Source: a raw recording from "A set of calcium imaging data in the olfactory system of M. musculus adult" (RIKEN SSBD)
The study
The authors use in vivo two-photon GCaMP imaging at several levels of the adult mouse olfactory system, comparing activity during nasal airflow (natural breathing, artificial sniffing or continuous flow) and during odors at several dilutions.

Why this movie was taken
It is one trial of a concentration series with amyl acetate, ethyl hexanoate and blanks, here amyl acetate 1:8100 (read from the file label). The mouse is alive and tracheotomized, with artificial sniffing, one cycle per 0.6 s (inferred). GCaMP3 reports calcium in olfactory bulb mitral/tufted cells, probably their dendrites in glomeruli (inferred). Both panels show the same 501 x 24 µm strip, 0.66 µm per pixel. Top: fluorescence, gray. Bottom: dF/F against the mean of 48-53 s: black no change, red +30%, yellow +80%, white +150% or more, blue -25%, cyan -50%. 198 frames, 0.111 s apart, each the mean of 3 scans, cover 48.0-69.8 s of a 73 s recording. Odor onset is not recorded; about 55 s is inferred from sampled trials of the series. The offset time is unknown. No motion or bleaching correction; the detector offset is not subtracted.

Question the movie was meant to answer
Does calcium in this strip change during the odor trial, and if so where, when, in which direction, and with any relation to the sniff cycle?

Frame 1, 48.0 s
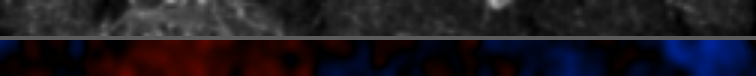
This strip crosses the olfactory bulb, where axons of sensory neurons sharing one odorant receptor converge on a glomerulus and excite the apical dendrites of its mitral and tufted cells. Those cells carry the signal to the cortex, while periglomerular and other interneurons inhibit them, so an odor can raise calcium in some glomeruli and lower it in others. GCaMP3 reports that calcium, which enters mainly with spikes and synaptic input, and it blurs fast firing. Because the mouse breathes through a tracheal tube, the pump alone sets nasal airflow. In other work, airflow itself activates some sensory neurons, so rhythm can exist without odor. Weak amyl acetate, expected near 55 s, will test how odor adds to that drive.

Now the bulb is probably at rest, in odor-free air. A bright, fibrous patch about 120 µm wide, bounded by darker gaps, is probably the dendritic tuft of one glomerulus; a compact bright body farther along may be a cell soma. The patch sits modestly above its own pre-odor mean, while neuropil at the far end sits below its mean. Calcium is therefore not uniform even at baseline, but one frame cannot separate sniff-driven activity from spontaneous fluctuation, noise or slight tissue motion.

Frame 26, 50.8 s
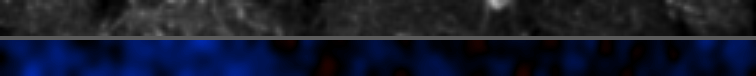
Before the expected odor, the mitral/tufted dendrites in the fibrous glomerulus are already cycling in calcium, once per sniff. Their GCaMP3 signal peaks near 48.1, 48.7, 49.3, 49.9 and 50.4 s, about +6 to +12%, and sinks to about -10 to -15% between, a regular 0.6 s rhythm. The patch's elevation at 48.0 s was therefore a passing phase, not a lasting difference between glomeruli. The match to the inferred pump cycle fits airflow-driven sensory input; in other work, both sensory axons and mitral/tufted cells lock to sniffs without odor (PMC7378796).

The neuropil beyond the darker gap follows the patch, while the middle of the strip swings only a few percent. The far-end neuropil has the same rhythm but peaks about 0.2 s later, so it lags the tuft by roughly a third of a cycle rather than opposing it. Its sensory input may arrive later, or inhibition may delay it. The fibers keep their positions and their pattern through highs and lows, so sideways drift is unlikely, but small pump-linked focus shifts could still add to this rhythm.

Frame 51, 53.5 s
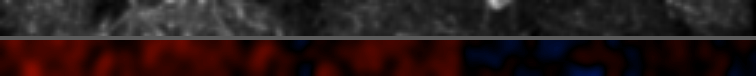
Still before the expected odor, the mitral/tufted dendrites of the fibrous glomerulus keep cycling in calcium with no lasting trend. GCaMP3 peaks near 51.1, 51.7, 52.3, 52.9 and 53.4 s, and falls to about -10 to -13% between, so every sniff-length interval holds one high and one low. The period and the swing match those before 50.8 s, which supports airflow drive through sensory axons. The 52.6 s dip stops along the tuft's slanted border, as expected if one glomerulus shares its input.

The far-end neuropil keeps its lag of about 0.2 s, low at 51.7 s while the tuft is high and raised at 51.9 s as the tuft falls. Later airflow input or delayed inhibition could explain this; one shared tissue movement would more likely change both regions at the same moment. At 53.5 s the rise extends mid-strip to a straight edge matching no visible anatomy, so a scan or brightness artifact is likelier than recruited dendrites.

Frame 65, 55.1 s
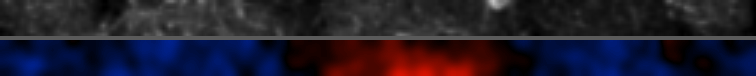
Mitral/tufted dendrites in the middle of the strip, between the fibrous tuft and the bright soma, have probably begun to respond to amyl acetate. Their GCaMP3 signal is near its mean at 54.9 s, then reaches about +30% at its core by 55.1 s, close to the inferred odor onset. One cycle earlier, at 54.5 s, this region was near its mean, so the usual rhythm does not explain the rise; a blank trial of the same strip stays within a few percent here. Its roughly 100 µm core suggests one glomerulus receiving odor-driven sensory input, though a single frame cannot show whether it will last.

The fibrous tuft and the neuropil on the far side dip about as they did at 54.5 s, so nothing yet indicates added inhibition. The tuft peaks at 53.5, 54.1 and 54.6-54.8 s, about 0.6 s apart, which supports sniff timing. Its fall within 0.2-0.3 s is fast, so a small pump-linked focus shift may contribute, but the far end peaks about 0.2 s after the tuft, as one shared shift would not readily produce.

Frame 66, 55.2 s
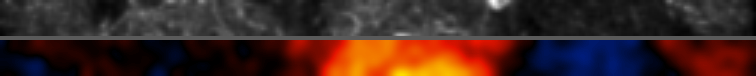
Mitral/tufted dendrites in the mid-strip are now clearly excited, probably by a burst of amyl acetate-driven sensory input. Within one frame their GCaMP3 signal climbs from at most about +30% to +50-60% over most of the region and nearly +80% at its core, above any earlier swing. Fibers there brighten in place, so sideways drift does not explain the rise.

At 55.1 s the rise was slightly larger nearer the soma; the side toward the fibrous tuft has now caught up, and both halves average nearly +50%. Two brighter zones are faintly separable, but they climb together to within one frame. One glomerulus with an unevenly driven tuft is therefore the simplest reading, although two neighbours sharing the same timing cannot be excluded.

The fibrous tuft returns to about its mean, on schedule for its next sniff-timed high near 55.3 s. The far-end neuropil rises moderately, perhaps in its usual rhythm. Tissue just beyond the soma stays below its mean, but whether odor inhibits it remains unclear.

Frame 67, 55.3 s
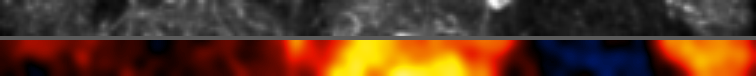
Amyl acetate-driven excitation has probably reached a second group of mitral/tufted dendrites, in the far-end neuropil. Their GCaMP3 signal jumps from about +13% to about +50-65% in one frame, and the fibers brighten in place up to a slanted border. This far exceeds the earlier swings, so my suggestion that the rise at 55.2 s was only the usual rhythm now looks too cautious. The steep climb comes about 0.1 s after that of the mid-strip, probably reflecting later sensory input or slower recruitment of this glomerulus.

The mid-strip dendrites keep rising, to about +80% over much of the region, but more slowly than in the previous interval. A narrow streak, about 10 µm wide, crossing the dark gap beside the fibrous tuft also climbs, to about +50% at its brightest. Its width suggests a process, perhaps a dendrite or a small bundle, rather than the edge of another glomerulus. The fibrous tuft itself rises only modestly, as its sniff-timed high predicts.

The dim tissue beyond the soma stays slightly below its mean without deepening, so fresh odor-evoked inhibition is not shown there.

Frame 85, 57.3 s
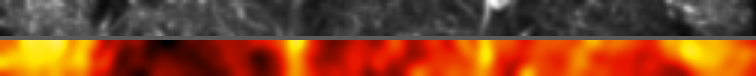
Amyl acetate has now recruited dendrites along most of the strip, with different time courses. The mid-strip mitral/tufted dendrites peak by 55.6 s at about +110-150%, then decay to about +30% by 57.3 s. The fibrous tuft also exceeds its old rhythm, at about +45%, but falls almost to its mean over much of its width. The near-end neuropil stays near +70-80%, so the odor has probably not ended; receptor adaptation or local inhibition could explain the decay.

The dim tissue beyond the soma is still near its mean at 55.6 s, but reaches +45-60% by 56.0 s, suggesting a slower-recruited glomerulus. Its earlier dip therefore did not herald lasting inhibition. With the far-end neuropil it peaks at 56.0 and 56.6 s and dips between, fitting sniff-paced input on a raised level, though focus shifts may contribute. A thin process beside the soma, probably its dendrite, stays bright, as does another in the gap beside the fibrous tuft.

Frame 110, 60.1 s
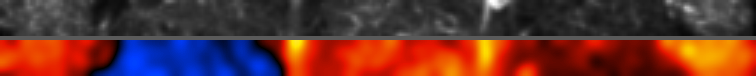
Mitral/tufted dendrites of the fibrous tuft have moved from brief excitation to sustained suppression. Their GCaMP3 signal slips to about its mean by 57.7 s, falls across nearly the whole tuft by 58.6 s, averages about -17% by 59.2 s, with about -25% at its deepest, and is still low at 60.1 s. Its sniff rhythm also shrinks, from swings of about 11% either side of the mean before odor to about 3%, although the mid-strip and far end keep pulsing strongly. The new level is close to the lows between the old sniff-timed bursts, as if the bursts driven by airflow were largely lost. Probably local interneurons, driven by neighbouring active glomeruli, inhibit this tuft, or its sensory input has adapted; GCaMP3 cannot separate these.

The suppression stops at the tuft's slanted borders while fibers hold position and neighbours stay raised, which argues against bleaching or a uniform focus shift. In other work, suppressed mitral/tufted glomeruli lie in the same field as excited ones (PMC11908152).

Elsewhere excitation wanes: near-end dendrites decline steadily to about +35%, while mid-strip dendrites dip to about +10-15% at 59.2 s and recover to about +30-35%, consistent with sniff-paced drive. Both thin processes stay bright. Odor offset remains undetermined.

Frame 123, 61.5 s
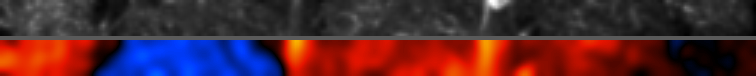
Mitral/tufted dendrites at the far end lose their odor excitation, falling from about +55-60% to near their baseline mean. GCaMP3 drops to about +20% at 60.5 s, rebounds to nearly +50% at 60.7-60.8 s, then keeps sinking. The next sniff-timed high, due near 61.4 s, reaches only about +12%. The fibers dim in place, and the dim tissue beyond the soma stays raised, making a general focus shift unlikely. The odor has probably just ended: in other trials of this strip that began at about the same time, odor excitation gives its last strong pulse at 61.1-61.4 s. Adaptation or local inhibition in this glomerulus could add to the loss.

Airflow drive evidently continues: mid-strip dendrites dip to about +15-20% at 60.3 s and reach about +40-45% at 61.3 s. The fibrous tuft stays suppressed, averaging about -12 to -21%, slightly deeper at 60.4, 61.0 and 61.5 s, one shared part of the inferred cycle. A weak sniff-paced modulation therefore persists beneath its suppression. Both thin processes dim slightly.

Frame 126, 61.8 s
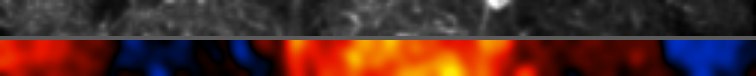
Mitral/tufted dendrites of the fibrous tuft abruptly break through their suppression while mid-strip dendrites fire up again. GCaMP3 in the tuft averages about -20% through 61.6 s, jumps to about -6% by 61.7 s and approaches its mean over much of the tuft by 61.8 s. This falls close to a sniff-timed high, and the previous one, near 61.2 s, reached only about -12%. Airflow drive is probably pushing through as inhibition or adaptation relaxes. One cycle cannot show whether recovery will last.

Mid-strip dendrites dip to about +15-20% at 61.6 s, then climb to about +50% on average, with spots near +70%, slightly above their 61.2 s high. Sensory input or shared disinhibition could explain this. Far-end dendrites instead sink steadily, without a pulse, from about their mean to -14%; their earlier sniff rhythm is missing, so this is a loss of drive rather than their old lagging phase. Near-end dendrites also decline. If the odor lasted as long as in other trials of this strip, about 6 s, it has just ended, which would let these glomeruli fall while inhibition on the tuft lifts. Fibers brighten in place.

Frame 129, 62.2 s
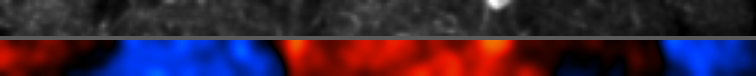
Mitral/tufted dendrites of the fibrous tuft sink back into suppression, so the 61.8 s recovery was a brief pulse. GCaMP3 falls frame by frame from near its mean to about -21% by 62.2 s, across the whole tuft. Mid-strip dendrites decline with it, from about +50% to +20-25% on average. A steep rise followed by a slower shared fall fits one airflow-driven burst and calcium clearance. The tuft then returns to its suppressed level while mid-strip stays excited, probably because the two glomeruli have different balances of input and inhibition.

Far-end dendrites do not rebound as the tuft falls; they deepen slightly to about -20%, which suggests lost drive or a suppression of their own. Near-end dendrites fade from about +20% to about +7%, and tissue beyond the soma approaches its mean, dipping below in patches. The thin process in the gap falls with them, from about +35% to +27%, and the one beside the soma drops from nearly +50% to about +33%. So many structures losing odor-period calcium together fits the end of the odor, though a falling sniff phase adds to it.

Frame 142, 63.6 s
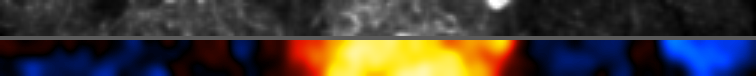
Mid-strip mitral/tufted dendrites are being re-excited in sniff-paced steps, each building on the last. Their GCaMP3 signal is high at 62.4-62.5, 63.1-63.2 and 63.6 s, about 0.6 s apart, and low at 62.2, 62.8 and 63.4 s. Troughs climb from about +20-25% through +35% to +50%, and the core reaches about +100-120% at 63.6 s, close to its first odor peak. Probably calcium from each burst adds to what has not yet cleared, while sensory input strengthens or inhibition relaxes. If the odor ended near 61.4 s, as the timing of other trials suggests, this is a post-odor rebound. Juxtaglomerular neurons can respond to the end of isoamyl acetate, and odor-inhibited ones can rebound (PMC3578271).

The fibrous tuft pulses at nearly the same times, nearing its mean at 62.4, 63.0 and 63.6 s and falling to about -16 to -20% between, so the 61.8 s pulse began a recurring rhythm rather than standing alone. Shared focus shift could add to these swings but not easily to the rising mid-strip troughs.

Far-end dendrites stay near -20 to -28% and have almost lost their rhythm, supporting local suppression or lost input. Near-end dendrites fall to about their mean even at high phases, so sniff phase alone does not explain their decline.

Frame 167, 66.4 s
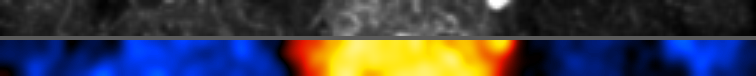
Mid-strip mitral/tufted dendrites build their second excitation to its ceiling. Their GCaMP3 signal dips to about +60% at 64.1 s, then pulses up to about +120-150% by 65.5 s, matching or slightly exceeding the first odor peak. At 66.4-66.5 s, four inferred cycles after the 64.1 s trough, it is still about +85-90%, so calcium between bursts is higher. The peaks level off after 65.5 s, at about +130% on average, perhaps as clearance balances input. Because excitation grows for about 4 s after the odor probably ended, a post-odor rebound or released inhibition is likelier than ongoing odor, although lingering odor cannot be excluded.

The fibrous tuft returns to near its mean at 64.2, 64.8, 65.4 and 66.0 s and falls to about -15 to -20% between, as its sniff rhythm predicts. Near-end dendrites now lie below their mean with it. Far-end dendrites stay near -20 to -25%, so their suppression or lost input persists at every phase. Tissue beyond the soma jumps from -3 to about +10-13% within 0.1-0.2 s, at 64.9-65.0 s, up to the far-end border, then fades by 65.4 s: a brief, single calcium event confined to that tissue, probably a spontaneous burst of a glomerulus there.

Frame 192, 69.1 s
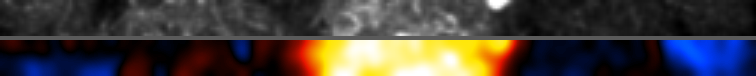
Mid-strip mitral/tufted dendrites have reached a plateau on which each sniff adds a similar burst of calcium. Folded on the inferred 0.6 s cycle, their GCaMP3 signal is high together at 67.3 and 69.1 s, about +110-150%, and low together at 67.7 and 68.3 s, about +65-95%. The equal highs support the levelling off suggested at 66.4 s: clearance probably now balances input. The soma at the region's edge varies only between about +70 and +80%, as slower somatic clearance would predict, though detector saturation could also flatten it.

The fibrous tuft keeps the same rhythm. Its highs edge just above its mean, up to about +5%, while its lows stay near -15 to -19%, about as deep as at 66.4 s. Airflow drive has therefore regained nearly its pre-odor size here, on a slightly lower level, so inhibition or adaptation has largely but perhaps not wholly eased. Near-end dendrites follow it. Far-end dendrites stay near -20% throughout, with almost no rhythm, so this suppression or input loss is local. Tissue beyond the soma remains near its mean at 66.8 s, the same phase as its 65.0 s rise, so that rise was not a regular sniff response.

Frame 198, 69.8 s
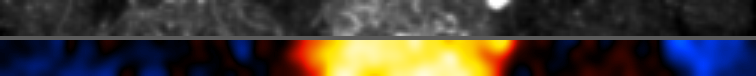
Mitral/tufted dendrites in the mid-strip and the fibrous tuft complete one whole sniff-length cycle. Mid-strip GCaMP3 falls from about +110-150% at 69.1 s to about +70% on average at 69.5 s and climbs back near its start by 69.7 s. The tuft falls to about -15% by 69.4 s, is back above its mean by 69.6 s, peaks at 69.7 s and drops again, with near-end dendrites following. The peaks lie about 0.6 s apart, so airflow still paces both glomeruli on a lasting mid-strip plateau.

Both groups lose roughly a fifth of their total signal within 0.3-0.4 s, fast for GCaMP3, so a small pump-linked focus shift may add to the swing. It is unlikely to be the main cause. Mid-strip now swings by about 10% of its fluorescence, against 3% before odor, while the far end swings by barely 1%, against 5%, and the fibers look alike at high and low phases. A shift set by the pump alone would have kept these proportions. The sustained levels stay opposite: mid-strip remains excited while far-end dendrites stay near -20%, probably inhibited or deprived of input. Tissue activity here thus outlasts by about 8 s an odor pulse that probably ended near 61.4 s.

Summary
Odor and airflow reach glomeruli through sensory axons, while local inhibition shapes mitral/tufted output. At 48-54 s, GCaMP3 in the fibrous tuft cycles every 0.6 s by about 11% either side of its mean, and the far end follows about 0.2 s later. Around the inferred odor onset, mid-strip dendrites rose at 55.1-55.2 s, far-end dendrites followed at 55.3 s, near-end and tuft dendrites by 55.5 s and tissue beyond the soma by 56.0 s, so amyl acetate probably recruited several glomeruli in sequence.

The responses then diverged. The mid-strip peaked by 55.7 s at about +110-150%, fell to about +10-15% in its troughs by 59.2 s, then climbed again from 61.8 s to a sniff-modulated plateau lasting to the end. The fibrous tuft was briefly excited, then suppressed from 58.6 s to about -15 to -20%, with its rhythm cut to about 3%; sniff-timed pulses returned from 61.8 s. Far-end dendrites fell from about +55-60% at 60.1 s to below baseline by 61.8 s and stayed near -20%. Near-end excitation faded to baseline by 62.8 s. In three ethyl hexanoate trials of this strip the odor response lasts about 6 s, so this odor probably ended near 61-62 s, and the second mid-strip excitation probably came after it. Local inhibition, adaptation and lost input are all possible causes of the falls.

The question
Largely answered. Calcium clearly changes, in both directions and by place: mid-strip excitation at 55.2 s, tuft suppression among excited neighbours at 60.1 s, and a high mid-strip beside a suppressed far end at 63.6 and 69.8 s. In a blank trial the mid-strip changes by no more than a few percent and the tuft keeps its rhythm, so these are odor-trial effects. One caution is that the far end drifts to about -10 to -15% at 55-62 s even in the blank. Fixed fibers and sharp borders argue against drift or bleaching as the whole cause. A 0.6 s rhythm runs through the whole movie. Its size changes differently in each glomerulus, and its timing moves in some, while the blank keeps one timing; pump-linked focus shift is therefore unlikely to be its main source. No sniff or odor signal was recorded, so onset, offset and pump timing stay inferred. Percentages are approximate because detector offset remains, and the true changes are larger.

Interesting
1. Mid-strip dendrites have a second excitation as strong as the first. In the ethyl hexanoate trials this glomerulus is excited during odor too, but afterwards shows only a slow rebound of roughly +10-25%. It could be a post-odor rebound, released inhibition or lingering odor. I am confident of the two peaks, and fairly confident the second follows the odor, but not of the cause. Recording odor concentration, varying its duration and imaging sensory axon terminals would test this.

2. The fibrous tuft and later the far-end dendrites switch from excitation to levels below baseline, at different times. In the ethyl hexanoate trials the tuft is suppressed to about -15 to -20% with little or no excitation first, so its suppression does not need its own prior response; lateral inhibition or altered airflow drive then becomes likelier than simple adaptation. I am fairly confident of the switch. Repeated odor and blank trials, stopping airflow and blocking GABA receptors locally would separate these causes.

3. Two thin processes brighten with odor but then part company. The one in the gap beside the tuft follows the near-end and far-end dendrites, falling from about +50% at 61.3 s to about +20% after 62.5 s. The one beside the soma follows the soma and stays near +50-70% during the second mid-strip excitation. They may be dendrites of cells tied to different glomeruli. My confidence is low, since their connections leave the plane. Volume imaging with a calcium-insensitive red marker and sparse labelling would test this.

